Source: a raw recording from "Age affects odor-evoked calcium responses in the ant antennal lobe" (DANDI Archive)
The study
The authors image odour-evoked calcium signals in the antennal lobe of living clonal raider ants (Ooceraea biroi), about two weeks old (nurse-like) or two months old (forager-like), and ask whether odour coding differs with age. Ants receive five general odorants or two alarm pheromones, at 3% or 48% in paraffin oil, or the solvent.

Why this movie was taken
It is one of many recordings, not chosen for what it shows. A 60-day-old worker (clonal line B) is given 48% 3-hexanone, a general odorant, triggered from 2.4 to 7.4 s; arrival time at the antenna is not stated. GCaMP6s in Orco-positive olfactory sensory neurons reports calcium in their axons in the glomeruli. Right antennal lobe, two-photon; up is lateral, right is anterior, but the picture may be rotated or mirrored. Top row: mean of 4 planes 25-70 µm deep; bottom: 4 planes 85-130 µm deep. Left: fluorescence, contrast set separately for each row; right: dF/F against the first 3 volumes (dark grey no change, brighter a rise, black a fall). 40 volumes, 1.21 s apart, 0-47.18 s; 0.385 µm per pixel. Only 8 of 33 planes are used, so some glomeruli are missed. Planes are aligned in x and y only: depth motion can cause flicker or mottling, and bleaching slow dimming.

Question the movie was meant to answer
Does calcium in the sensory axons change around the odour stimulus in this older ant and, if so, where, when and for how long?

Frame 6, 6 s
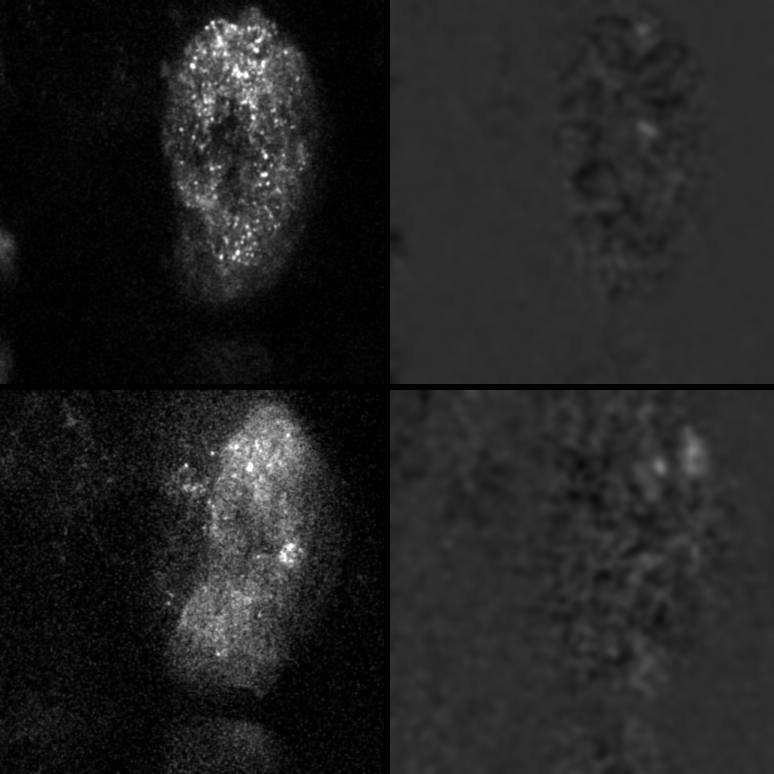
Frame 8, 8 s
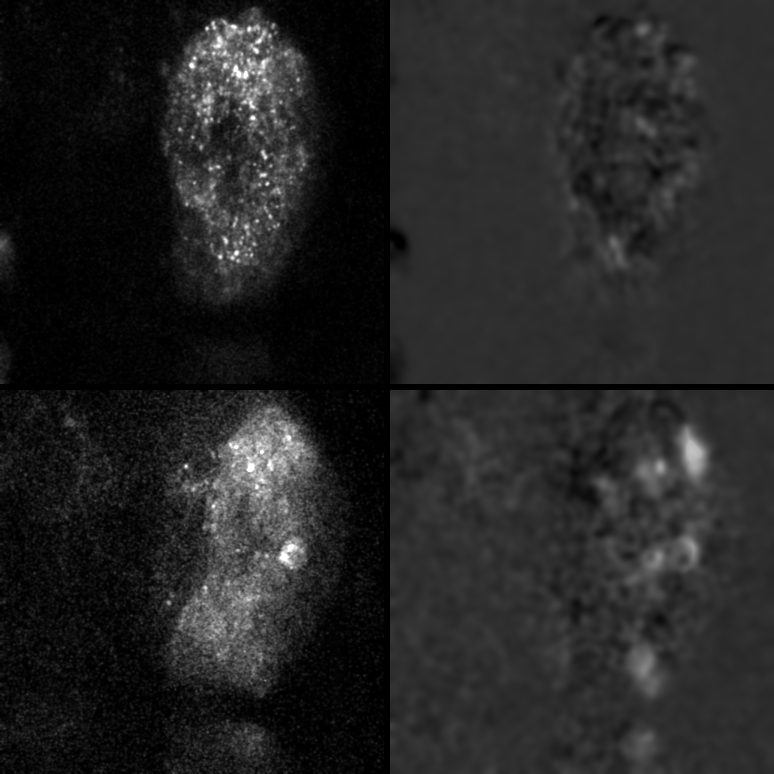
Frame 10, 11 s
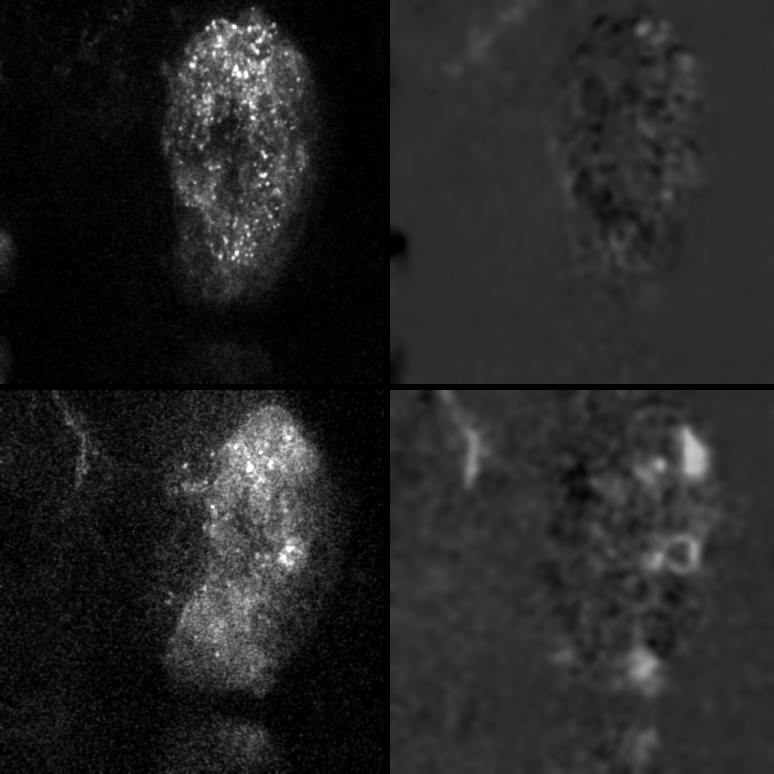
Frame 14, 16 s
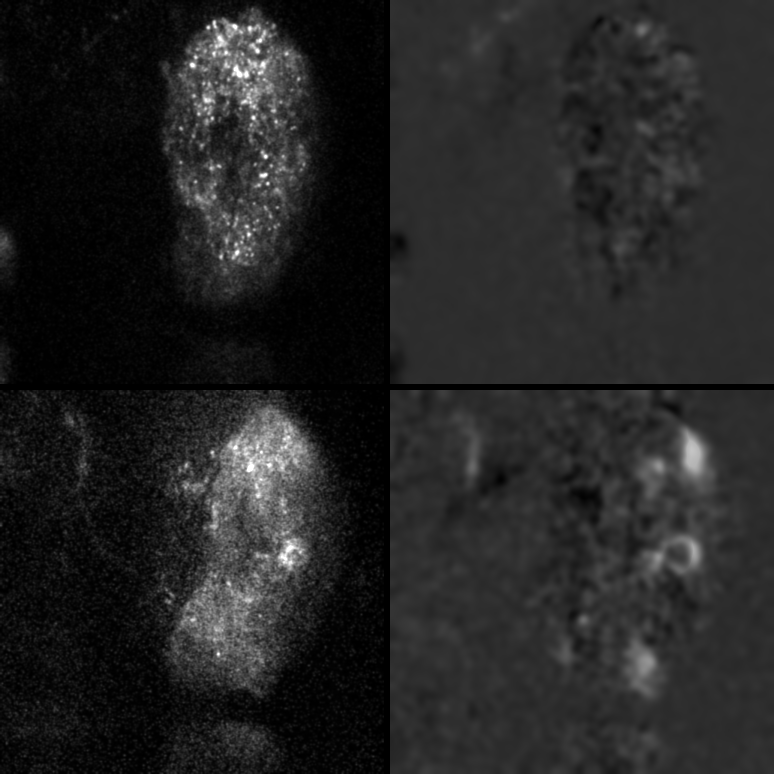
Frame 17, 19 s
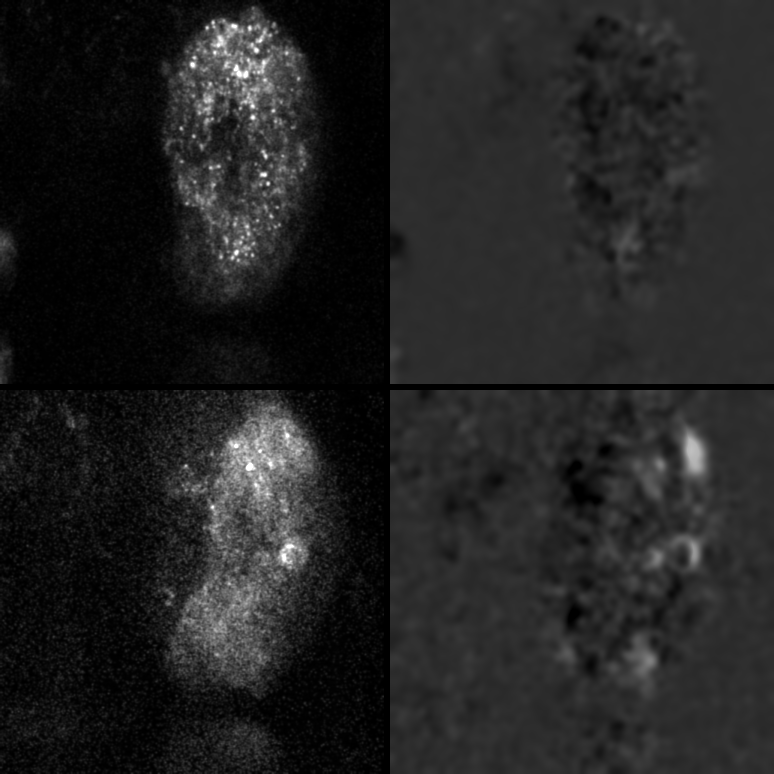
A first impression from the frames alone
Two 3-hexanone-responsive axon groups recover at very different rates. Frames: the lateral-anterior patch rises from 6 s, roughly doubles its signal, stays high to about 19 s and is still about 30% above rest at 47 s. The medial patch peaks at 10-15 s, halves by about 20 s and reaches the mottling by 34-38 s. Both share one antenna, odour pulse and indicator, so GCaMP6s lag or lingering odour acting equally on all neurons does not easily explain the difference. Inference: receptor-Orco affinity or adaptation, presynaptic GABA inhibition, or terminal calcium clearance may differ between neuron types. High-affinity neurons could keep firing as residual ketone falls while low-affinity neurons drop out. The notes report the same order of recovery in a second recording of this ant. Motion at the dim lobe margin could still supply part of the long tail.

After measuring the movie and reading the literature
Odour-driven brain spots fade at different speeds
After the same puff of 3-hexanone, one spot of smell-neuron endings in an old ant's brain stays bright longer than another, in two of two recordings of that one ant, but correcting for image drift shrinks the gap to about one and a half fold, and the cause was not tested.

What could not be tested comes first: no solvent or 3% movie, no odour trace, and only 8 of 33 planes averaged into two images, so depth could not be corrected. The cause is therefore open.

Smell neurons with different receptors end in different glomeruli of the ant's antennal lobe, so one puff is read out by several neuron types. The first reader saw two patches brighten together after 48% 3-hexanone and fade at different speeds.

That order is seen in two of two recordings of one ant. The lateral-anterior patch reaches 134% above rest at 12 s, 107% at 19 s and 43% at 47 s; the medial patch reaches about 104%, halves by 19 s in one box (24 s at the median box) and is at 6-17% from 34 s. Similar peak sizes in the repeat argue against response size as the reason.

The contrast is overstated. Unresponsive tissue dims by 7-15%, and a fibre outside the lobe flares while the medial patch peaks. Projection of four planes, three-volume baselines and dim margins could all add to the gap. With neighbouring unresponsive tissue as reference, decay times are 29 against 21 s and 40 against 24 s, and the medial patch no longer reaches rest. Remaining signal still differs by about 0.2 in both recordings. A second correction gives overlapping intervals in the main movie. Nor are there two groups: corrected, several other sites outlast the lateral-anterior patch, and in the repeat the medial patch is close to another lateral site.

If one patch is simply more sensitive to lingering ketone, it should also start sooner. It does, by 0.4 s and 1.8 s, the first within one volume's duration. But over six sites early rise and long tail are unrelated. Sensitivity to residual odour remains my first choice, at about 45%, by inference. Motion alone, receptor shut-off or clearance, and inhibition stay possible. A medial site in another ant fades slowly to the alarm alcohol, but correction reverses the comparison.

The source paper reports slower decline of 3-hexanone responses in one alarm glomerulus of old ants and, by caption, plots six glomeruli. Prolonged and brief responses of olfactory axons are known in flies (PMC5960692), as is receptor-specific response duration (PMC4735300). What is left is a modest example from one ant. The next step is three-dimensional alignment across the three repeats per odour, then comparison of ants given 3% and 48% with measured odour.

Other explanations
1) Depth motion, bleaching or dim-edge background makes the whole gap (about 20%). For: lobe dimming, the fibre flare at M's peak, the overlapping joint-fit intervals in the main movie. Against: both patches are dim margin sites, the order repeats, and the annulus correction leaves a late/early gap of about 0.2 in both recordings. Motion surely inflates the gap.

2) Different receptor shut-off or terminal calcium clearance (about 13%). For: receptor-specific prolonged firing is known in fly larvae (PMC4735300); the absence of an onset-tail correlation leaves it open. Against: no direct test. A medial site decaying slowly to the alarm alcohol in another ant (tau 25-48 s) would argue against fixed fast clearance, but the match is assumed and the corrected comparison with the central site reverses.

3) Different presynaptic inhibition (about 12%). For: GABA receptors sharpen fly terminals (PMC4994068). Against: untested here.

4) Indicator saturation alone (about 3%). Against: similar peak dF/F in the repeat with different decay (1.05 and 1.02); resting calcium is unknown, so dF/F is an incomplete test.

Mixtures or something else: about 7%.

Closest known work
PMC5960692 (opened, passages; nearest for different decay between glomeruli): fly olfactory neuron axons show on, off and prolonged calcium responses. Differs in insect, indicator (GCaMP1.3), 20 s window and checked odour pulses.

PMC11265976 (source, opened): slower decline of 3-hexanone responses in PG_b of old ants. Same odour, age and indicator; compares ages within a glomerulus, not glomeruli within an ant.

PMC4735300 (opened, passages): methyl propionate gives prolonged firing through Or42b but not in Or59b or Or22a neurons. Same contrast, measured as spikes in flies.

PMC4994068 (opened, passages): strong odour prolongs firing, sharpened by GABA receptors at terminals; voltage imaging in flies.

PMC5524537 and PMC2841603: seen in searches, not opened. The source's 2023 reference 18 was not found in the searches; an id I guessed was not in the open collection.

What is left as new: only that this pair of sites in one ant differs about 1.4-1.6 fold after correction.

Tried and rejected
Display grey values: dropped, since change panels are smoothed and dim pixels damped. Two clean classes: rejected, sites form a range. Return of M to rest: not supported after correction. In-plane shift: unlikely as the cause, at most 1.3 px per half lobe. Onset as a sensitivity test: supports the LA-M pair, not the six sites. Alarm-alcohol test of fixed clearance: inconclusive. Component-based motion removal: unreliable alone, as it may remove real decay and ran to meaningless tau for dim sites in two other movies. Late bright spot near x 219, y 148 from about 25 s: not pursued. A check output was cut before the last movie.

Changed on review: my first version misplaced several time points, said LA and M both barely respond to the alarm ketone (LA is about 20%; the medial site gives 10-55% depending on the box), and called the patch under the lobe fastest without saying that correction removes this in the main movie.

